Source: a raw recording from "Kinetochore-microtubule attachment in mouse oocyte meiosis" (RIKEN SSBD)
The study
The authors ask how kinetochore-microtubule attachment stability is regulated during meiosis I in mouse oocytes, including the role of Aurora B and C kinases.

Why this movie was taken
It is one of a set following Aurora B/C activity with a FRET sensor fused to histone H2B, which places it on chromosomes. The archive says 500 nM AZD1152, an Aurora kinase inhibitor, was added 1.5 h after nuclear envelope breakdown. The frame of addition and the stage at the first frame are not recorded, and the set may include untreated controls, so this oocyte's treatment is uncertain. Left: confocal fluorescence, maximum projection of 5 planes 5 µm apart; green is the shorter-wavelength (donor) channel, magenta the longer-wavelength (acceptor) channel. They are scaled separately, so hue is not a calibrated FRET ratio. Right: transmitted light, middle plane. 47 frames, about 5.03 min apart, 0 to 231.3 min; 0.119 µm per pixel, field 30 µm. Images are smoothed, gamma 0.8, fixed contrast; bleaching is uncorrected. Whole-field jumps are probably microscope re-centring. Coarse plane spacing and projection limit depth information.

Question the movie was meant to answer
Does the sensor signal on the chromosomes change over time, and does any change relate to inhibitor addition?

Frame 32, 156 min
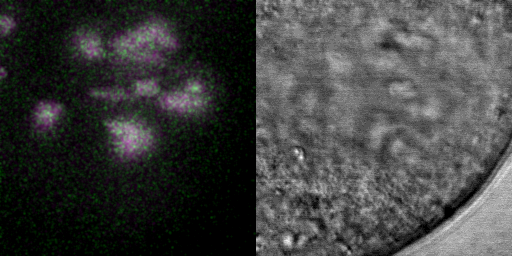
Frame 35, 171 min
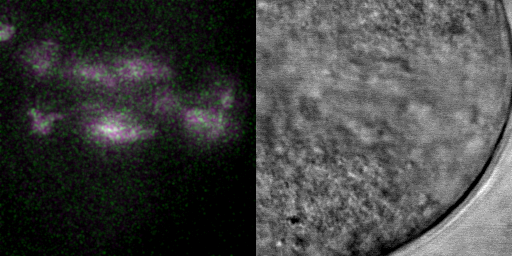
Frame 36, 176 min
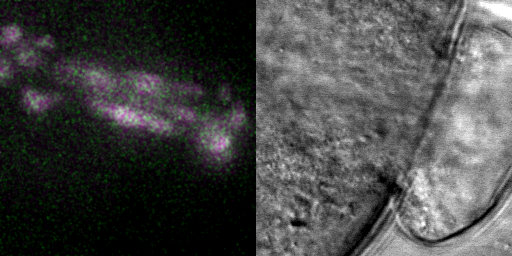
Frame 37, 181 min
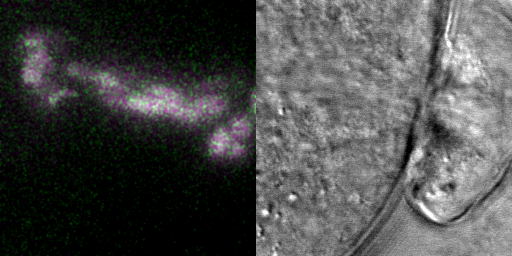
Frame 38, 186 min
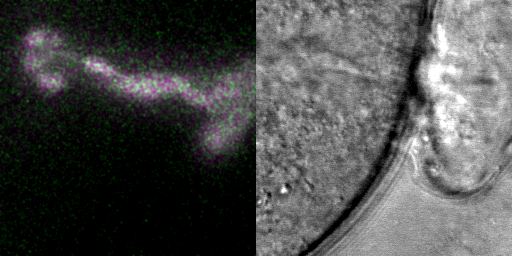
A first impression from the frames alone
Polar-body lobe and chromosome separation begin without a preceding metaphase plate. Chromosomes are still scattered or strung in rows at 166-171 min, and within one interval a large lobe with chromatin on both sides of its base appears. No frame shows a compact equatorial plate. In mouse oocytes, joint Aurora B/C inhibition is known to override the spindle checkpoint, so the low-phosphorylation sensor state makes override a plausible cause. That causal link is inference. Chromosomes drawn apart before any alignment could show how far segregation can go without biorientation.

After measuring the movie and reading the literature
Egg divides with chromosomes only loosely gathered
In one mouse egg, division began after its chromosomes had gathered only loosely and briefly, with stragglers left out, and then collapsed back; this resembles the published effects of blocking the Aurora B and C enzymes, although whether this egg received the drug is not recorded.

What cannot be tested comes first. This oocyte's treatment is unrecorded, no untreated control is identified, and there is no checkpoint, cyclin B or microtubule marker. The claim also rests on 1 oocyte of 4 movies.

The finding says that the polar-body lobe came without a prior metaphase plate. In outline this holds, but not as worded. The lobe is abrupt: smooth cortex at 171 min, large lobe at 176 min, with chromatin over both sides of its base. The chromosomes just before lie in rows along the division axis, only 55-66% of chromatin falling in the best 8 µm along that axis.

Two measurements go against the wording. With the axis left free, frame 26 (126 min) has 83% of its chromatin in an 8 µm band, within the 79-90% of the plated oocyte L1. It lasts about one frame and leaves a straggler about 12 µm away, so it is loose and incomplete. And chromatin threads between separated masses appear from frame 30, half an hour before the lobe, so frames 34-35 may already be anaphase.

Projection could have produced part of the impression. L23 showed an edge-on band, then a ring view that scores as low as this movie (0.59-0.69). A missed complete plate is less likely here, because chromatin spans 16-27 µm along a division axis lying largely in the image plane, but with planes 5 µm apart it stays open (about 15%).

All 3 oocytes that elongate their chromatin (L16, L22, L23) end with one chromatin body inside the visible cortex; only L16 and L23 show chromatin in a clear lobe, and L1 does not divide. In L16 the donor falls 39% and the acceptor rises 19% in 40 min. Donor bleaching alone would not raise the acceptor, and the direction fits lost Aurora B/C phosphorylation. The other three movies show no such change. Checkpoint weakening with failed cytokinesis under Aurora B/C inhibition is the best inference, about 65%. Phototoxicity is not excluded: L1 never divides, so it does not test cytokinesis.

The source paper's text could not be opened; the abstract does not mention this. PMC3937256 describes misalignment, cytokinesis failure and checkpoint bypass under Aurora B/C loss, including AZD1152 for the first two, and polar-body retraction with dominant-negative Aurora C. PMC4614028 and PMC11461192 report extrusion despite misalignment. Only the half-hour poleward stretch before the lobe might be new, in one oocyte. Interest is low.

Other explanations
(a) A complete plate missed through tilt or the 5-plane projection (about 15%). For: planes 5 µm apart; L23 turns from edge-on band to ring between frames 20 and 21 and then scores as low as this movie; frame 26 is band-like. Against: in frames 32-36 the division axis lies largely in the image plane, yet chromatin spans 16-27 µm along it; the straggler in frames 24-27 is clear.
(b) Anaphase began from the loose band around frames 29-31, so frames 34-35 are already anaphase (about 45%; compatible with the main explanation, and it contradicts the timing in the finding). For: band at frame 26, threads from frame 30. Against: fraction rises again at frame 32; 25-30 min lead over the lobe, against roughly 2-3 frames of visible elongation in L22 and L23. Alternative: poleward scattering in prometaphase.
(c) Ordinary checkpoint leakiness with misaligned bivalents, no drug effect (about 10%). For: rare misaligned bivalents do not affect the first division (abstract of PMC3898714). Against: many chromosomes off the equator, failed cytokinesis.
(d) Phototoxicity or poor oocyte health (about 10%). For: collapse in 3 of 3 elongating oocytes under repeated imaging. Against: L1, same number of frames, forms an orderly plate, though it never divides and so does not test cytokinesis.

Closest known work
Nearest opened: PMC3937256. It states that AURKC-DN oocytes, like oocytes in high AZD1152 or ZM447439, show misaligned univalents and cytokinesis failure; that AURKC-DN oocytes begin to extrude and then retract polar bodies; that univalents suggest APC/C activity and homolog separation; and that inhibiting AURKB in AURKC-mutant oocytes bypasses the checkpoint. Same: misalignment, attempted division, retraction, same drug. Differs: no H2B FRET signal in the same cell, and no pre-lobe poleward stretch in the passages read. Left as new: at most that timing detail, in one oocyte.
PMC4614028 (opened): Zwint-1 knockdown gives premature extrusion with misaligned homologs and lost Mad2, H2B live imaging. Differs: other perturbation, no retraction in passages read.
PMC11461192 (opened): AURKC-only oocytes extrude polar bodies despite severe misalignment. Differs: genetic; MII eggs counted.
PMC7363986 (opened): cites Yoshida 2015, inhibitor at 3 h after GVBD raised correct attachments. Differs: no division phenotype.
PMC3220673 (opened): one bivalent can keep the checkpoint active; discusses escape with univalents. Differs: no Aurora inhibition.
PMC3898714 (abstract only): first division unaffected by rare misaligned bivalents.
Lane et al. 2010 (title only) and Sharif et al. 2010, PMC2995614 (title only; not in the open collection).

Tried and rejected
Second-moment axes were unreliable with outliers and frame edges; replaced by 10-90% widths and an 8 µm band fraction at three thresholds. That fraction used an axis I fixed per movie, so I repeated it with the axis free; this raised frame 26 from 0.76 to 0.83 and weakened the no-plate claim. Registration across the lobe's appearance failed (error metric 0.32). Ratios were not compared in absolute terms between movies. My earlier count of L22 as lobe-forming was withdrawn after overlays.

